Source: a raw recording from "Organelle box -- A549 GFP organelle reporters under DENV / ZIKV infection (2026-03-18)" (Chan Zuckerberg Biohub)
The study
Live human A549 lung adenocarcinoma cells, each well carrying one GFP-tagged organelle marker, were imaged in 3D on a spinning-disk confocal with dengue virus, with Zika virus or uninfected (two control wells).

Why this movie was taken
It is one of many fields in a systematic collection and was not chosen for what it shows; it may be uneventful. This field is from well D1, to which Zika virus was added (dose not given). Left: GFP-tagged MAP4, a marker for microtubules, as a maximum projection that may not span the cells' whole depth; shown reduced, with gamma 0.7 and fixed contrast, so the brightest parts can saturate. Right: the same field in label-free phase, one plane, reconstructed from brightfield. 0.353 µm per pixel. Only 4 frames, at 0, 6, 12 and 18 h after the first; filming began a few hours after virus was added. Cells can move, divide or detach unseen between frames. No channel reports which cells are infected. No correction for bleaching, drift or focus was added. Fields of one well may overlap and are not independent replicates.

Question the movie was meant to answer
Do the MAP4 pattern, cell shape or cell number change over 18 h in a Zika virus well, and would any change differ from that in uninfected wells?

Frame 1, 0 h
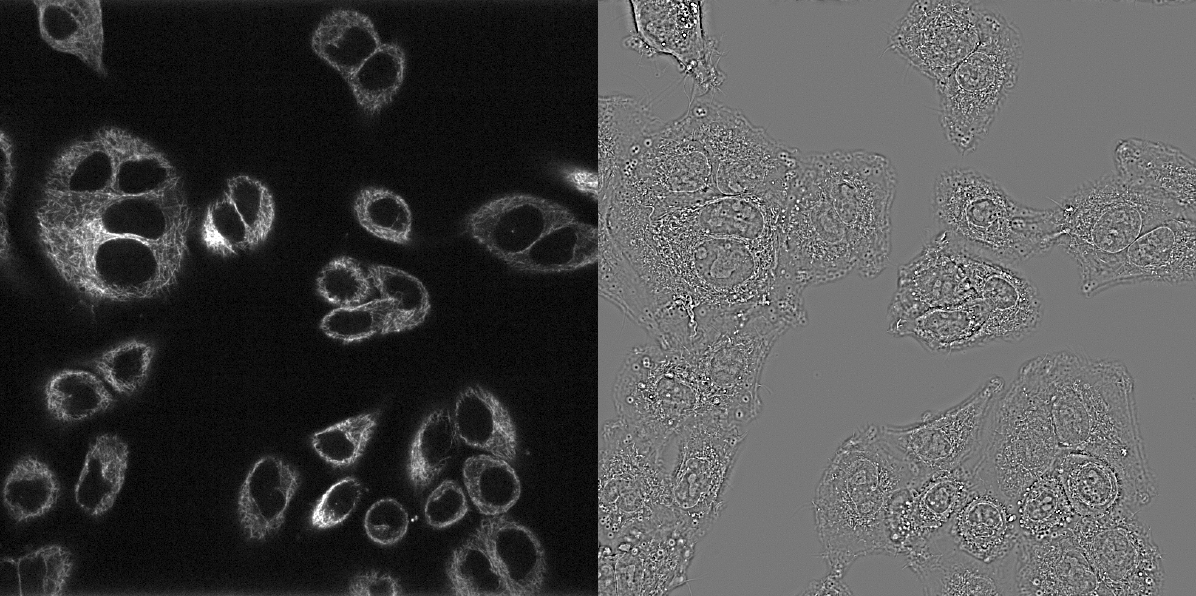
These A549 lung carcinoma cells carry GFP-tagged MAP4, which binds along microtubules and stabilizes them, so the label reports the tracks on which motors move organelles and vesicles and from which dividing cells build spindles. Zika virus replicates in the cytoplasm on remodelled ER membrane. In other infected cells, microtubules and intermediate filaments have been seen to rearrange into a cage around these perinuclear factories. The series asks whether such a rearrangement, or rounding and cell loss, develops here over 18 h.

At this first time point, the population looks attached and in interphase. MAP4 decorates a fine, interwoven filament mesh around dark nuclei that exclude it, and no spindle is evident. Phase shows flat cells spread well beyond the MAP4 signal, so their thin margins probably lie outside the projected depth; the perinuclear rings cannot be read as collapsed microtubules.

One large territory holds four nuclei, with microtubules squeezed into bright strands between them, and a smaller neighbour holds two. These may be multinucleate cells or tightly apposed ones. MAP4 brightness varies between cells, perhaps through expression level or cell thickness. With virus added only hours earlier and no infection marker, none of this can be assigned to Zika.

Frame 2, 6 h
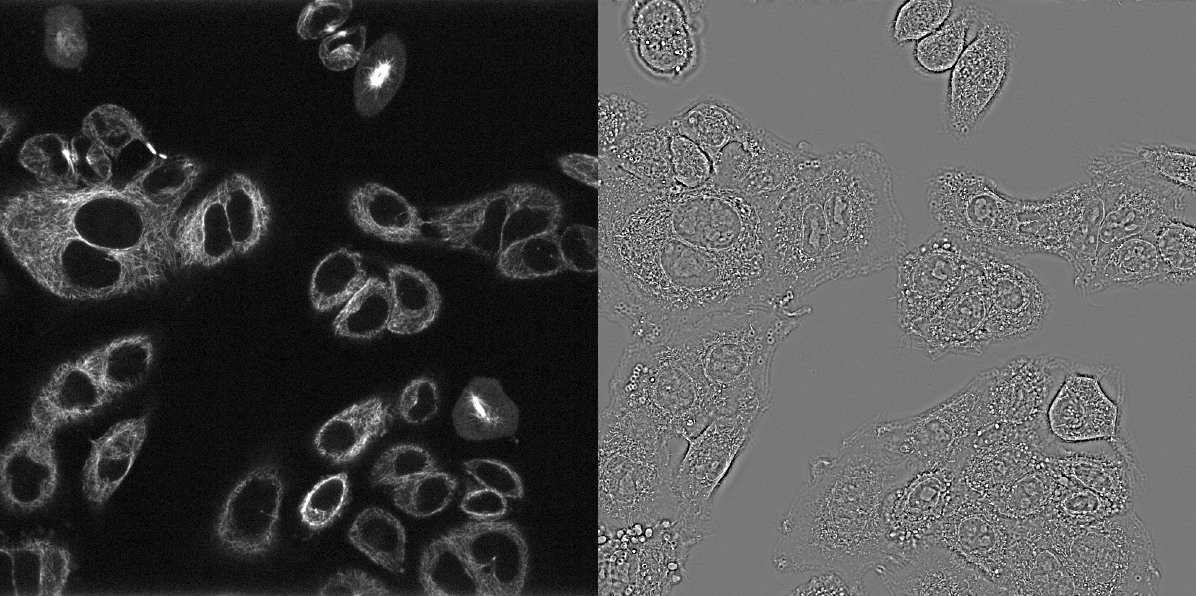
Cells in this well are actively dividing and repurposing their microtubules from interphase tracks into spindles. Two cells now concentrate MAP4 in a compact spindle-like array, with only diffuse signal elsewhere, as expected when the interphase mesh disassembles at mitotic entry. One spindle looks bar-like, the other more like an aster, perhaps because of its orientation.

Other cells have reached cytokinesis. Beside the large cell, bright bundles link two pairs of small daughters; one bundle has a dark gap, probably the midbody's dense overlap zone. Another pair at the upper edge is similarly linked. The two upper nuclei of the earlier four-nucleus territory therefore probably belonged to separate cells that divided; the lower two still share one microtubule mesh.

One cell at the upper left has rounded up with hazy MAP4, which could mean mitosis or detachment. Most others keep an extended filament mesh, without obvious collapse. Division continues here, but infection of these particular cells remains unknown.

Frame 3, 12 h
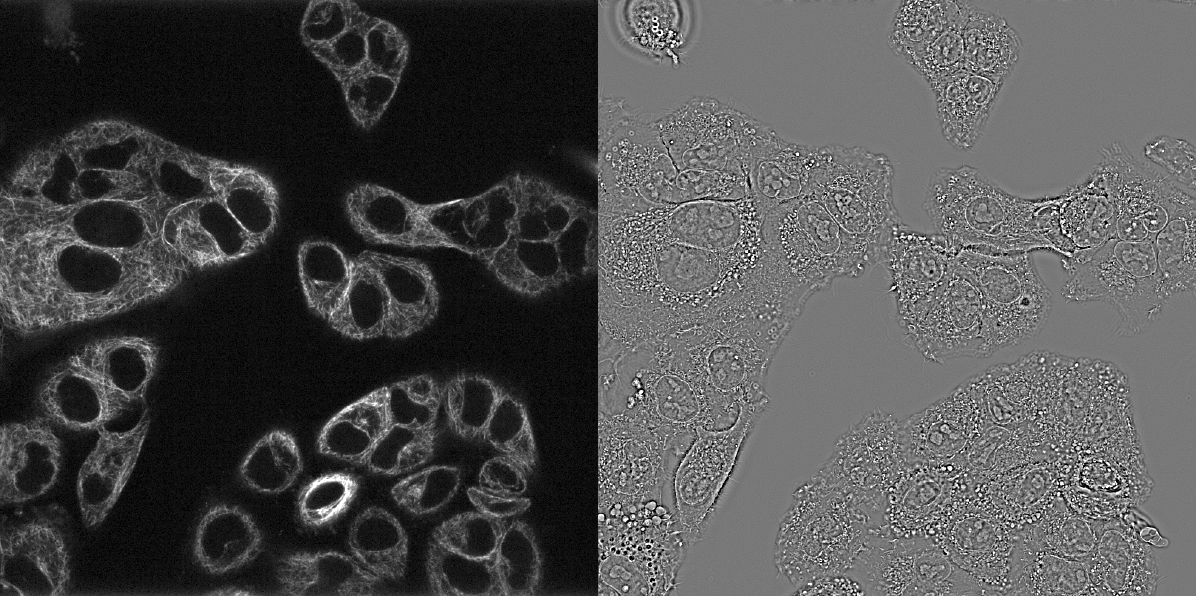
The dividing cells have left mitosis and rebuilt their interphase microtubule arrays, so neither spindle seen earlier appears to have been held in a lasting arrest. Where the two spindles stood, closely paired nuclei now sit in filament mesh, probably the daughters. The small cells beside the large one have also lost their bright intercellular bundles and respread, as expected when midbody microtubules disassemble after cytokinesis. No new spindle is evident.

The rounded cell at the upper left did not respread: its MAP4 signal has fallen to about a third of its 6 h level and phase shows it granular and ragged. Death is likelier than mitosis, though rising out of the projected depth would also dim it. Below the large cell, the tapered cell has contracted behind thick, sharp borders but keeps its filaments. A cell at the lower left has become filled with round vacuoles. Zika causes ER-derived vacuolation in other cells [PMC6971992], but a cell in an uninfected well of this series also has large vacuoles at 12 h.

Several nuclei look indented beside dense, swirled MAP4 patches, including one in the two-nucleus neighbour. In Zika-infected A549 cells a microtubule cage can enclose the nucleus and clustered replication vesicles [PMC13288479], but a centrosomal array or overlapping cells could also do this, and uninfected cells show indented nuclei too. Most cells keep an extended mesh, so no general collapse is evident.

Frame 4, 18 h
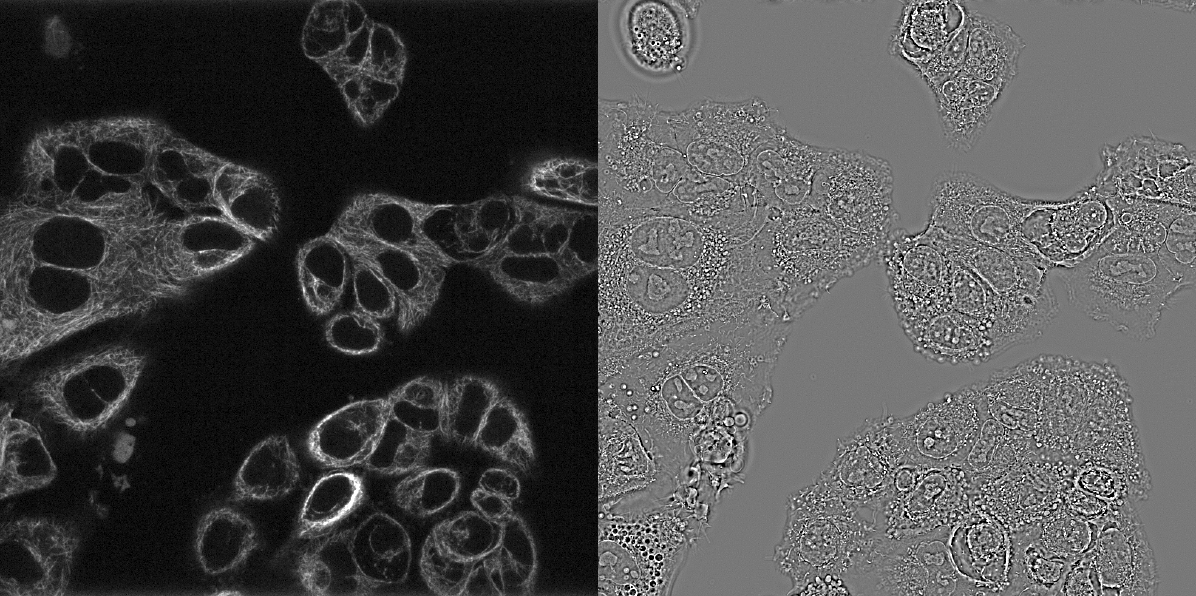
A cell has now clearly died. The tapered cell below the large one had contracted but kept a filament mesh at 12 h; only diffuse MAP4 blobs and scraps remain, with blebs and fragments in phase. This suggests apoptosis, in which the cytoskeleton breaks down as the cell fragments. The rounded upper-left cell is still an intact, rounded body, its weak MAP4 no lower than at 12 h and now partly streaked. It is probably dying or dead, but this frame does not settle it.

The pair of nuclei just above the dead cell has survived, now pressed together inside one microtubule ring with a thin MAP4 strand between them. It is probably one binucleate cell, though a tightly apposed pair remains possible. In the two-nucleus neighbour beside the large cell, the nuclei instead lie in separate arrays, so that pair is probably two cells. The vacuolated cell holds still more vacuoles yet keeps filaments, so vacuolation has not meant rapid death here.

Several cells in the crowded clusters have become rounded bodies with sharp, often crescent-shaped phase borders. Inside them the mesh has thinned to a rim with loose inner arcs, where at 0 or 6 h most had ordinary arrays. Infection-driven retraction with a microtubule cage around perinuclear inclusions could explain this, as could overlap or one cell engulfing another. Most cells, including the large one, keep extended meshes, and no spindle is evident. Only infection staining could tie any of this to Zika.

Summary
A549 cells use microtubules as transport tracks in interphase and rebuild them as spindles for division; MAP4 reports both states. At 0 h the cells were attached, with fine meshes around their nuclei. At 6 h two cells held spindle-like arrays, and bright bundles linked small daughters beside the large cell and at the upper edge. By 12 h interphase meshes had returned at these sites, so mitosis probably completed; no spindle was seen at 12 or 18 h. The large cell kept two nuclei in one extended mesh throughout.

One cell clearly died: a tapered cell at the lower left, already contracting at 6 and 12 h, fragmented by 18 h, probably by apoptosis. A second, at the upper left, was already narrowed at 0 h, rounded by 6 h and weak in MAP4 from 12 h, but still an intact body at 18 h; its death is probable, not shown. Another lower-left cell had some vacuoles at 6 h, was filled with them at 12 and 18 h, and still kept filaments. In crowded groups, rounded bodies with sharp borders and sparse inner MAP4 arcs became common by 18 h.

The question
The movie answers partly for change and not for Zika's role. The MAP4 pattern changes reversibly through division, while rings, inner arcs and indented nuclei become more frequent at 12 and 18 h; most cells keep extended meshes. Shape changes include rounding, contraction, vacuolation and fragmentation. Cell number appears to rise: MAP4-excluded spaces, a rough stand-in for nuclei, went from about 30 to 43. They also rose in four uninfected fields (for example 22 to 35 and 16 to 39) and a second field of this Zika well (17 to 40), so no loss of growth is established.

Indented nuclei, compact bright MAP4 rings and a vacuolated cell also occur in uninfected fields, so none is specific to virus. The sharp-bordered rounded bodies are the best candidate difference. At 18 h sharp phase borders totalled about 120 µm in each of the two Zika fields and 19–73 µm in the four uninfected ones, but this measure also picks up dying, rounded and dividing cells, and uninfected fields reached similar totals at earlier times. Two of the four uninfected fields held spindles at 18 h and neither Zika field clearly did, but such events are few. Fields within a well are not independent, no channel marks infection, and six-hour gaps hide the sequence of events.

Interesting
1. Cells may be entering one another, or retracting around viral inclusions. At 18 h, rounded bodies with sharp, crescent-shaped phase borders lie within or against neighbours, with curved MAP4 rings around them. Entosis, known from cancer cells [PMC7563411], engulfment of dying cells, overlap, or a microtubule cage like that reported in Zika-infected A549 cells [PMC13288479] could explain this. Confidence is moderate that the bodies are real, low on cause; membrane and infection labelling, 3D stacks and faster imaging would test it.

2. The pair of nuclei below the large cell came together. It had separate arrays at 0 h, intermingled ones at 12 h and apparently one ring around two touching nuclei at 18 h. Phase shows no clear border between them earlier, so the cell may have been binucleate all along; fusion or close apposition is possible. Confidence is low; mixing two cytoplasmic colours would test fusion.

3. A compact cell in the lower cluster, probably the same one, has MAP4 massed at one pole at 0 h, a full perinuclear ring at 6 h and a thicker one at 12 and 18 h. Its total signal rises about 1.7-fold between 6 and 12 h, a minimum because the brightest parts saturate. Bundling, higher expression or cell thickness could cause this, and an uninfected field also has a compact bright ring. Confidence is moderate that the ring is real, low on cause; tubulin, vimentin and Zika envelope staining would help.

